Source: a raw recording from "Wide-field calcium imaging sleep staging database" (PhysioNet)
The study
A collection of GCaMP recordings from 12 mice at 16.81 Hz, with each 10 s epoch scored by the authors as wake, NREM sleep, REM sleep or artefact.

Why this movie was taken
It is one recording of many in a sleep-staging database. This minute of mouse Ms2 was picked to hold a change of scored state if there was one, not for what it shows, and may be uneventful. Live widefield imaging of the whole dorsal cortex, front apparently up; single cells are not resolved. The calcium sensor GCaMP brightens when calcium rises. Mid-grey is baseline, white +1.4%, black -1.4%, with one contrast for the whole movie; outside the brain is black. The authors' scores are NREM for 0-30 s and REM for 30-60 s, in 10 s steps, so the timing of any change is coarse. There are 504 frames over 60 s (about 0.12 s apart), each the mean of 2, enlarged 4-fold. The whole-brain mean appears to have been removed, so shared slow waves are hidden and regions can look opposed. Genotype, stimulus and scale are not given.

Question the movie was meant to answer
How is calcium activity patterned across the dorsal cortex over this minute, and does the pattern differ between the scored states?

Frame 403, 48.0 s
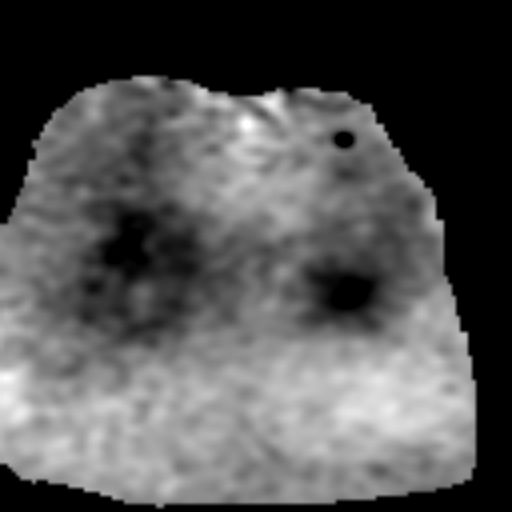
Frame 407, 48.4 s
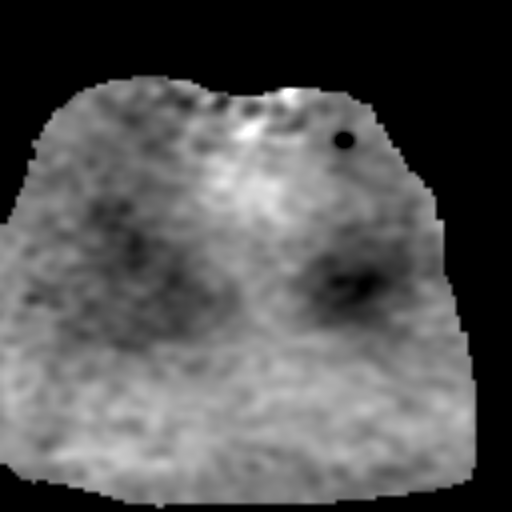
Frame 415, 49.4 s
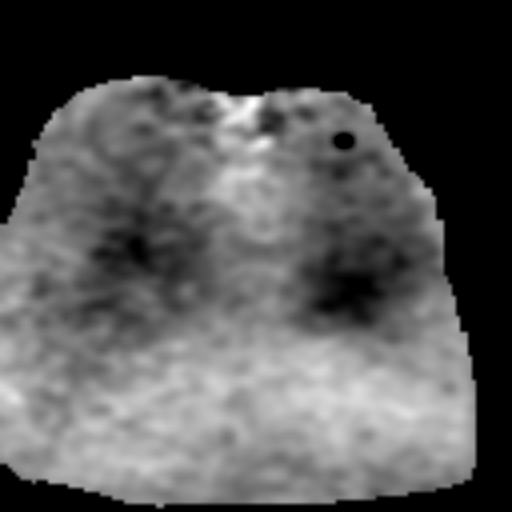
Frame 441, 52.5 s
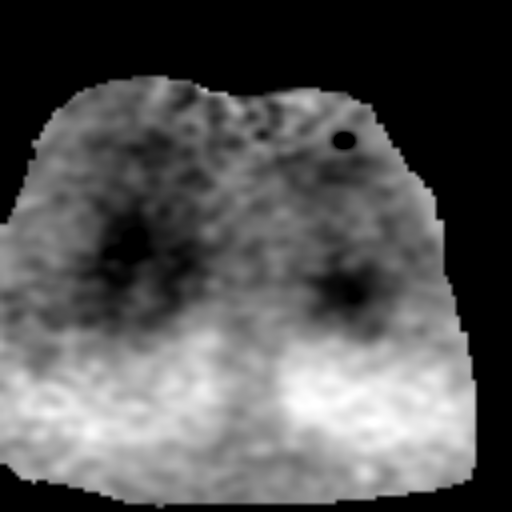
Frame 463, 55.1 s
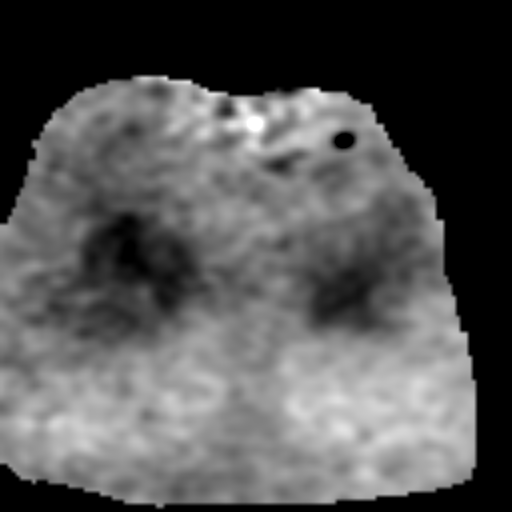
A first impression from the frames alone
A roughly nine-second cortical state inside scored REM that starts and ends in fast, paired steps. Seen: both somatomotor areas fall within about a quarter of a second (47.7-48.0 s, from about -0.7% to -1.1%). They stay mostly near -1% and then recover together at 57.0-57.2 s, while the visual excess makes the opposite step each time. Depth varies separately on each side in between. Known: GCaMP can follow steps this fast, whereas blood volume is usually slower, and single down states usually last less than a second. Inference: this could be a metastable REM substate, perhaps phasic REM, entered and left through a shared thalamic or brainstem input. With the brain-wide mean removed, a shared shift in activity outside the somatomotor areas could produce the same map.

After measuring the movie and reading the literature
A sharp-edged swell of a known REM pattern
In one minute of mouse sleep, calcium signal over movement and touch areas fell abruptly relative to visual areas, the difference swelled and shrank over nine seconds, and it ended with a weaker step; the pattern is known from REM sleep, and the double-edged form was seen once.

During REM sleep the back of the mouse cortex tends to be active while motor areas are quiet. In this minute that opposition is strongest from 47.7 to 56.9 s, within scored REM. Is it a discrete state with a stepped start and finish?

The decisive tests cannot be run: there is no eye, face, EEG or EMG trace, no blood reference, and the brain-wide mean has been removed. Cause is therefore untested, as is the absolute sign in each area.

The entry is real. In about three frames both somatomotor areas darken by about 0.4% and visual areas brighten. The step passes whole-trace (p=0.017) and family-wise smooth-trend tests (p=0.001), survives moved regions and has no matching image shift. The exit is weaker: joint somatomotor recovery, but p=0.37 or 0.06-0.08 by itself, with a detector of low power at that size.

Between them the signal is not flat. Right visual cortex rises from 0.54 to 1.25% and the overall contrast peaks near 53-54 s. Yet a smooth ramp is not enough: sharp edges plus a ramp beat either alone by about 20 BIC units, and right somatomotor cortex by itself prefers a plain box. That supports the first reader in part, and went against my first reading. The model comparison is post hoc and uncalibrated.

Related slow episodes occur in 4 of 4 other NREM-to-REM movies and not in the wake/NREM movie, but one begins in NREM and the rule favours movies that change between halves. A fast entry appears in 1 of 5, Ms6_fc7 (p=0.028, but not by the stricter test). Abrupt edges at both ends appear in 0 of 5, though some episodes run to the end of the movie. A larger step occurs in NREM in Ms2_fc3. So neither fast steps nor the two-ended form is established as a REM property.

The nearest opened paper, PMC9653484, already reports this opposition in REM with global signal removal, and its increase in phasic REM, eye-movement bouts and after pontine waves. Its component is more retrosplenial and its general events are about 0.9 s. Rat vascular surges average 9.6 s (PMC6299136), so uncorrected blood could shape the ramp, though not a 0.3 s edge.

Averaging two frames cannot make the step. Mean removal can make part of the opposition, but a uniform offset does not explain a focal somatomotor minimum. Cutting to one minute truncates other episodes. What remains new is one episode's shape: sharp edges with graded drive inside.

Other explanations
1. Metastable substate with its own entry and exit, about 15%. For: box-plus-triangle beats triangle by 19 BIC units on the contrast, right somatomotor alone prefers a pure box, mixture BIC prefers 2-3 components over one. Against: visual areas ramp strongly, exit step not significant alone, two-ended form 0 of 5, no dwell-time statistics from one episode.
2. Slow haemodynamic part, about 20% as main cause of the ramp. For: rat REM vascular surges last 9.58 +/- 9.19 s (PMC6299136); mouse REM has large blood-volume changes (PMC7758068); correction undocumented. Against: entry in about 0.3 s is too fast for blood (established knowledge); brain-wide surges would mostly leave with the mean.
3. Mean removal: can create the opposition in part (about 50% contributes, not exclusive). A visual rise alone would darken the rest evenly; the map instead has a focal somatomotor minimum with median change 0.01-0.02%. It cannot tell absolute fall from a smaller shared change.
4. Motion or focus, about 3%.
5. Chance: under 5% for entry; about 25% for exit.

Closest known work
PMC9653484 (opened, passages), nearest: cortex-wide calcium imaging of mouse sleep. Same: global signal removed, visual/retrosplenial high and motor suppressed in REM, large fluctuations within REM, higher in phasic REM, tied to eye-movement bouts and P-waves. Captions of Fig. 4b,d describe REM component traces with 10 s scale bars that may show similar swings (figures not seen). Left as new: only the box-plus-ramp time course of one nine-second episode; the passages read describe no such form.
PMC6299136 (opened, passages): rat phasic REM vascular surges of mean 9.58 s. Same time scale; differs in blood volume, brain-wide extent and species.
PMC7758068 (opened, passages): mouse REM blood volume; bears on contamination.
PMC13270127, PMC13692555, PMC8219679, PMC12351276 (not opened, search openings only): brainstem infraslow dynamics around REM, human infraslow REM rhythms, retrosplenial-hippocampal coupling in phasic REM, human phasic/tonic differences.

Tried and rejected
Free sigmoid-plus-slope fits were unconstrained. Whole-field registration failed before 31 s through noise locking, replaced by high-pass, averaged windows with an injected-shift control. A first run of that test crashed. My first draft said the pattern fell back to near baseline at 48.3 s; that rested on one frame of the projection (0.22). The contrast there is -0.60, against -0.45 before and -0.69 to -0.72 after, so I withdraw it. My first draft also called the episode simply graded; the model comparison went against that. Mixture modelling cannot separate two levels from a skewed swing. ROIs in other mice were set by eye. Ms7, Ms1 and Ms10 were not opened (limit of 5).

